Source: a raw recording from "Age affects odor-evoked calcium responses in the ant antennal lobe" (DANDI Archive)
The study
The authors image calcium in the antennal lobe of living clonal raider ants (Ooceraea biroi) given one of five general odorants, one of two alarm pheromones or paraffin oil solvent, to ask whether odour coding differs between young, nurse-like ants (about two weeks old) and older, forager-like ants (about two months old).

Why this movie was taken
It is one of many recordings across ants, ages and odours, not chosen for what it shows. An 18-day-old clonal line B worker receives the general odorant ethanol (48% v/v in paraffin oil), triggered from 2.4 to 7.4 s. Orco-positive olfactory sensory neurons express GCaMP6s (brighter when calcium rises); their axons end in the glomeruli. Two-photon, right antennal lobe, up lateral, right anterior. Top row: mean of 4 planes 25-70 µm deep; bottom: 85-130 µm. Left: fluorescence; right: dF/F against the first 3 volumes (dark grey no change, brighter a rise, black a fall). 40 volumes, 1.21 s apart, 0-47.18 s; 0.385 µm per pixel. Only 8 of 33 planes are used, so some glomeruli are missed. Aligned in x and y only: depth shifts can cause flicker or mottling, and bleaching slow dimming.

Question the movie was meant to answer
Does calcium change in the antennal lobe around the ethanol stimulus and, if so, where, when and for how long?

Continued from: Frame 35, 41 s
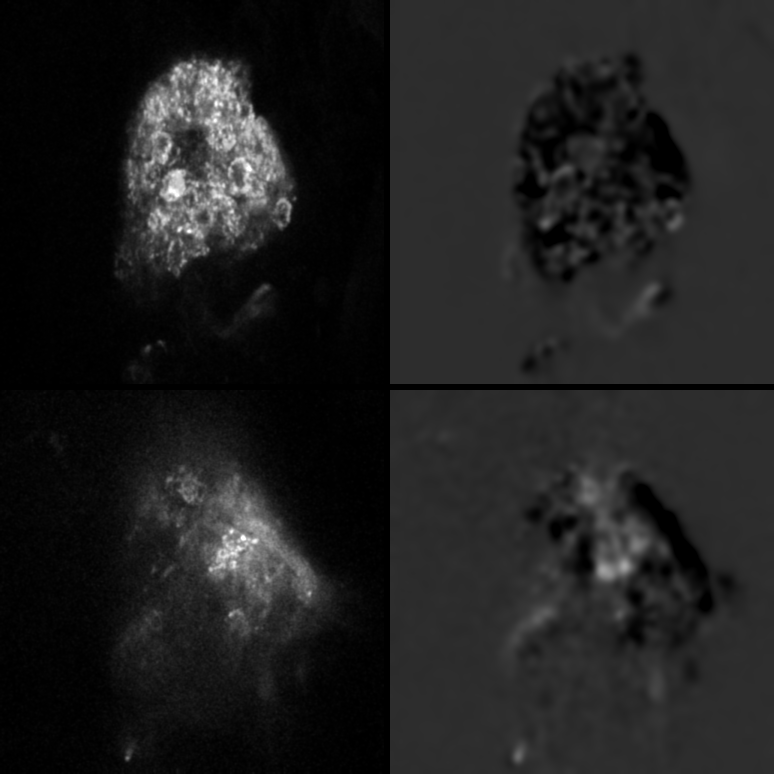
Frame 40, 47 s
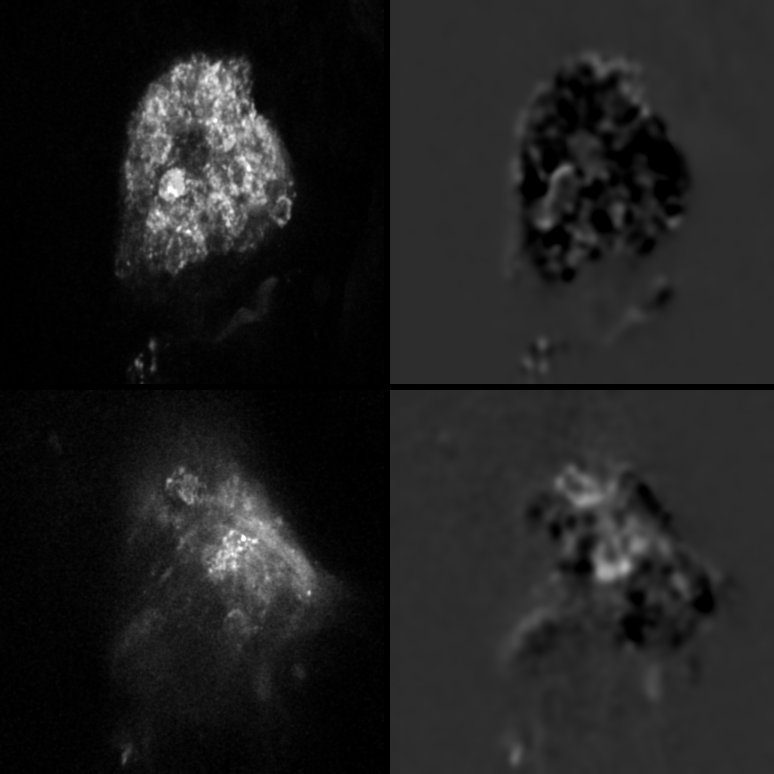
The sensory terminals show no clear new ethanol response by the end, about 40 s after the trigger ended, while the lobe keeps moving. The dark anterior-lateral edge of the deep lobe nearly vanishes at 42 s, returns at 46 s and partly clears at 47 s, as spots beyond the superficial lobe's medial side appear, disappear and reappear with it. This coupling suggests repeated switching between positions, probably from muscle or body-fluid movement, so the return at 41 s was not a lasting settling.

The central deep terminals stay about 15-30% above rest, which could be a lasting depth offset or altered resting calcium, but the deep lobe as a whole is within about 5% of its starting brightness even though its texture is still displaced. Depth offset alone therefore produces mottling here, not the broad rise seen after ethanol. At 47 s a ring brightens at or beside the first lateral-posterior glomerulus; displaced rim or spontaneous firing could explain it, and no later volume can decide. Superficial glomeruli stay mostly below baseline as their rings blur.

The best-supported responses are therefore that glomerulus's early rise, peaking at 8.5 s and near rest by 24 s, the broader deep wave peaking at 12 s and fading by about 34 s, and a weak, brief rise in the lateral superficial glomeruli.

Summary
Orco-positive sensory neurons carry odour information from the antenna to antennal lobe glomeruli, where spikes open calcium channels in their terminals and GCaMP6s brightens. Before ethanol, the sampled terminals showed resting labelling and only small, probably movement-related changes. By 4.8 s, about 2.4 s after the trigger began, one deep lateral-posterior glomerulus, or a tight cluster, brightened strongly. It peaked about 150% above rest at 8.5 s, then fell gradually to about 40% at 17 s, 25% at 21-23 s and near rest by 24 s, as expected when odour leaves the receptors and terminals clear calcium. A second, broader wave followed: a neighbouring focus rose from about 6 s and merged with central and anterior-medial terminals, so that the deep lobe was some 75% brighter at 12 s and then decayed over about 20 s. Lateral superficial glomeruli rose weakly, by about 20% on average, peaking at 7-8.5 s and ending by 13-15 s. Depth movement added mottling throughout, and the lobe later shifted repeatedly, most dramatically at 39-40 s, probably through muscle contraction or body-fluid pumping.

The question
Yes, in large part. Calcium very probably rises in the deep lateral-posterior glomerulus from 4.8 s to about 24 s, in the wider deep lobe from about 6 s to 30-34 s, and in lateral superficial glomeruli from about 6 to 13 s. The 0, 8, 12 and 28 s frames show before, peaks and decay. Movement alone is a poor explanation for the deep wave: at 41-47 s the tissue is at least as displaced, yet its total brightness is near baseline. A second ethanol recording from the same ant repeats the order and places of all three rises, with a weaker deep wave peaking at about 10 s, whereas propionic acid in this ant, with comparable tissue shifts, gives no such wave. Two other young ants given ethanol show no comparable deep wave, so it may vary between ants or depend on which depths were sampled. The number of responding glomeruli is uncertain, the 47 s ring is ambiguous, and no solvent trial was compared. Unsampled glomeruli may also have responded.

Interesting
1. The deep response comes in two phases. The first glomerulus peaks at 8.5 s and is half recovered by about 16 s; the second focus peaks at 12 s, nearly 5 s after the trigger ended, and is half recovered by about 21 s. Less sensitive receptors, an offset response or slower clearance could explain this. Moderate confidence in the timing, low in the cause. Test: vary ethanol concentration and pulse length while measuring odour at the antenna.

2. The same ant's deep wave differs in size between two ethanol recordings, about 75% against 35%, although the early glomerulus leads in both. Adaptation, a different delivered dose or a different depth could explain this. Low confidence. Test: repeat the pulse at fixed intervals with solvent trials and a calcium-independent reference fluorophore.

3. The lobe makes abrupt, largely reversible excursions, notably at 39-41 s. I am fairly confident that this is movement, but not of its source, and any link to ethanol is speculative; similar jumps occur under propionic acid. Test: record head and antennal muscles and body-fluid pulsation during imaging, comparing odour with solvent trials.

